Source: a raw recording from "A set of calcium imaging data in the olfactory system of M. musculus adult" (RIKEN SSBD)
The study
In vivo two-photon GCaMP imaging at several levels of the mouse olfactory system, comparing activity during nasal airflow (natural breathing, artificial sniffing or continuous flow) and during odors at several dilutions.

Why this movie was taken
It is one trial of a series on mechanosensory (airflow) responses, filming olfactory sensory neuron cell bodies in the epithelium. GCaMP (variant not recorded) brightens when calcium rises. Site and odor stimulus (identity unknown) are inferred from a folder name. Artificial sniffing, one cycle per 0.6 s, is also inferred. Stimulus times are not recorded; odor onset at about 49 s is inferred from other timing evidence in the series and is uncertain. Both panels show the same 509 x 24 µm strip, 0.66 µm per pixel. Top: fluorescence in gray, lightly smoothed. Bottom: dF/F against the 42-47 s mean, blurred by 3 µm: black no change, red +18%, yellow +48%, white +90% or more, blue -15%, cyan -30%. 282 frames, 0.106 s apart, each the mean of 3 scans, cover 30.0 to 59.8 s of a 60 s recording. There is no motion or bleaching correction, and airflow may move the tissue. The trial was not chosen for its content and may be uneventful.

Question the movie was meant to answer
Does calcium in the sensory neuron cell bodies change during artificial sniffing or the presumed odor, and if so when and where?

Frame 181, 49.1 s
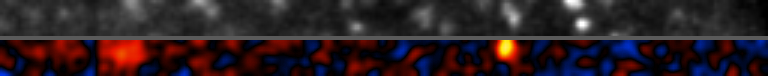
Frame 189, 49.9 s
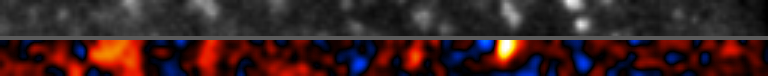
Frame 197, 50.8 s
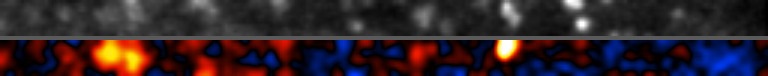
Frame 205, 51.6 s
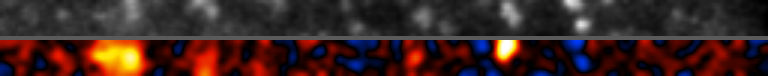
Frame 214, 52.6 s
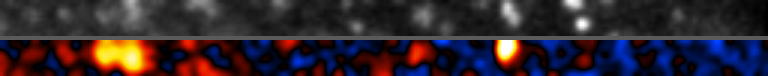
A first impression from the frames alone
Two neighboring responders exchange the lead: one probably peaks early, the other about 1.5-2 s later. Seen: the center farther from the bright pair is the stronger or equal one at 49.5-50.8 s. Its partner overtakes it by 51.2 s and is strongest near 53.8 s, when the farther center is already weaker than at 52.1 s. My earlier note said both climb together and that their time courses do not separate them; the whole sequence weakens that. Inference: these are two neurons with different kinetics, perhaps different receptors or sensitivities to one odor, or one adapts sooner. Sniff-paced focus swings of about 10 percentage points in the farther center could produce part of the exchange, so single views are not enough.

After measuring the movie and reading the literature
Neighboring smell cells respond at slightly different speeds
Two spots about 15 micrometers apart in a mouse's nose lining, probably two smell-sensing neurons, begin to brighten within about 0.1 second of each other, but one reaches half its response 0.2 to 0.3 seconds sooner in 3 of 3 recordings; it has no robust lead in brightness and does not fade earlier, and such differences between these cells are already known.

Not testable here: whether the two spots carry different receptors, how they respond to other odors or doses, and whether tissue outside the focal plane contributes. Also against the finding: far fades first in 0 of 3 trials, and raw sniff-cycle averages show no lead for it.

Two spots about 15 µm apart in the mouse olfactory epithelium brighten to a presumed odor. The first reader thought they swap the lead, the far spot peaking 1.5-2 s before the near one. I converted the color panel to dF/F and measured this movie and both sister trials.

What holds is small. The far spot reaches half its plateau sooner in 3 of 3 trials, by 0.34, 0.32 and 0.17 s (SD about 0.05). This survives unmixing, motion regression and a third footprint for a fast patch at the strip edge (0.27, 0.41, 0.21 s). The far spot rises more steeply rather than starting earlier: the near spot crosses 10% one frame sooner in 2 of 3 trials. Peaks keep the order, clearly in 2 of 3 trials, 0.3-1.1 s apart.

The exchange of lead is mostly a product of single frames. Over whole sniff cycles the raw spots are level at 49.8 s, and near is then larger. Unmixing in two gives the far spot a one-cycle lead of 2-4 points in 3 of 3 trials, above the pooled noise, which counts for the reader; a third footprint cuts it to -0.3, 1.4 and 2.3. The 8-point leads seen in single views are inflated by sniff modulation of 3-4 points and frame noise of about 4. The far spot's late signal is an equal or larger share of its plateau.

The best account, about 75%, is two neighboring sensory neurons with modestly different rise speeds. Identity as single cells, and any cause, are inference. The main rival, about 25%, is faster out-of-focus signal in the far spot. The near spot's own upper edge is also faster, and a background-like signal of 15, 15 and 7 points would erase the difference, against 5-8 points measured; in one trial that is enough if it entered only the far spot.

None of this is new. Zak et al. 2020 (PMC7335155) report that sensory neuron response kinetics are highly diverse within one field and stable across trials, and PMC9354957 shows 410 cells with varied waveform and latency. The source paper was not found, so whether it plots this pair is unknown. What remains is one more example, under artificial sniffing, and a warning about reading lead changes from single frames.

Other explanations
1) Fast background or out-of-plane signal in far (about 25%). FOR: top rows of near are themselves faster than its body (49.80, 49.70, 49.82 s vs 49.9 s) and a still faster patch lies between the spots at the strip edge (49.26-49.38 s). Subtracting a left-background-shaped signal of about 15, 15 and 7 dF/F points from far alone abolishes the difference; the measured background is 5-8 points, so in _6 it would be enough if it entered far only. AGAINST: in main and _5 two to three times the measured background is needed; the difference survives a third footprint in 3 of 3 (that fit put the patch at its position limit, so it is approximate).
2) Sniff-locked motion or focus. FOR: landmark moves at 1.65 Hz and both spots carry sniff modulation. AGAINST: difference unchanged after motion regression; landmark drift at most about 0.3 px (0.2 µm) in plane. Explains much of the single-frame swing; axial motion is not measurable here.
3) Indicator nonlinearity in identical signals. AGAINST: at equal near level (50%), far is 44-47% rising and 42-43% decaying; a gap of 2-4 points is weak evidence.
4) Early adaptation of far: 0 of 3 trials, about 5%.
5) One cell split in two: about 5%, footprints 14 µm apart.

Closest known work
Nearest: PMC7335155 (Zak et al. 2020, passages opened): calcium response kinetics across sensory neurons in one field are highly diverse, and each cell's waveform is remarkably stable across trials of one odor when respiration is stabilized (Supplementary Fig. 1, not viewable). Same: diversity and trial stability. Different here: artificial sniffing, unknown odor, one pair.
PMC9354957 (2022, passages opened): 410 odor-modulated sensory neurons in one field with waveform and latency varying from cell to cell (caption of Fig. 3C-E). Different: 60 s methyl tiglate, freely breathing mouse.
PMC6597857 (2019, passages opened): artificial inhalation, axon terminals in glomeruli; variance in latency, rise time and duration. Different: not cell bodies.
Left as new: only that one neighboring pair shows it under paced artificial sniffing.

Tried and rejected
Far fading first: 0 of 3. Lead in raw cycle averages: none beyond noise in the main rise, but two-footprint traces show a small one in 3 of 3, which weakens with a third footprint. Left/right halves of each spot as null: near halves agree within 0.1 s; far halves differ by up to 0.16 s in main, so the null is about half the effect there. Fast-term fits: a bulk or bright term lowers residual SD only from 2.05 to 1.91 or 1.79 against 0.73 in baseline (bright trace clipped). Motion regression: no change. Duplicated frames: none. Display: the 3 µm blur mixes the spots and would shrink, not create, a difference; the 0.106 s averaging is shorter than it; a fixed per-pixel baseline rescales a trace without shifting it, unless background is mixed in. Clipping at +90% does not reach the cycle-averaged spot traces. Excerpting single frames could, and partly did, produce the striking swap.

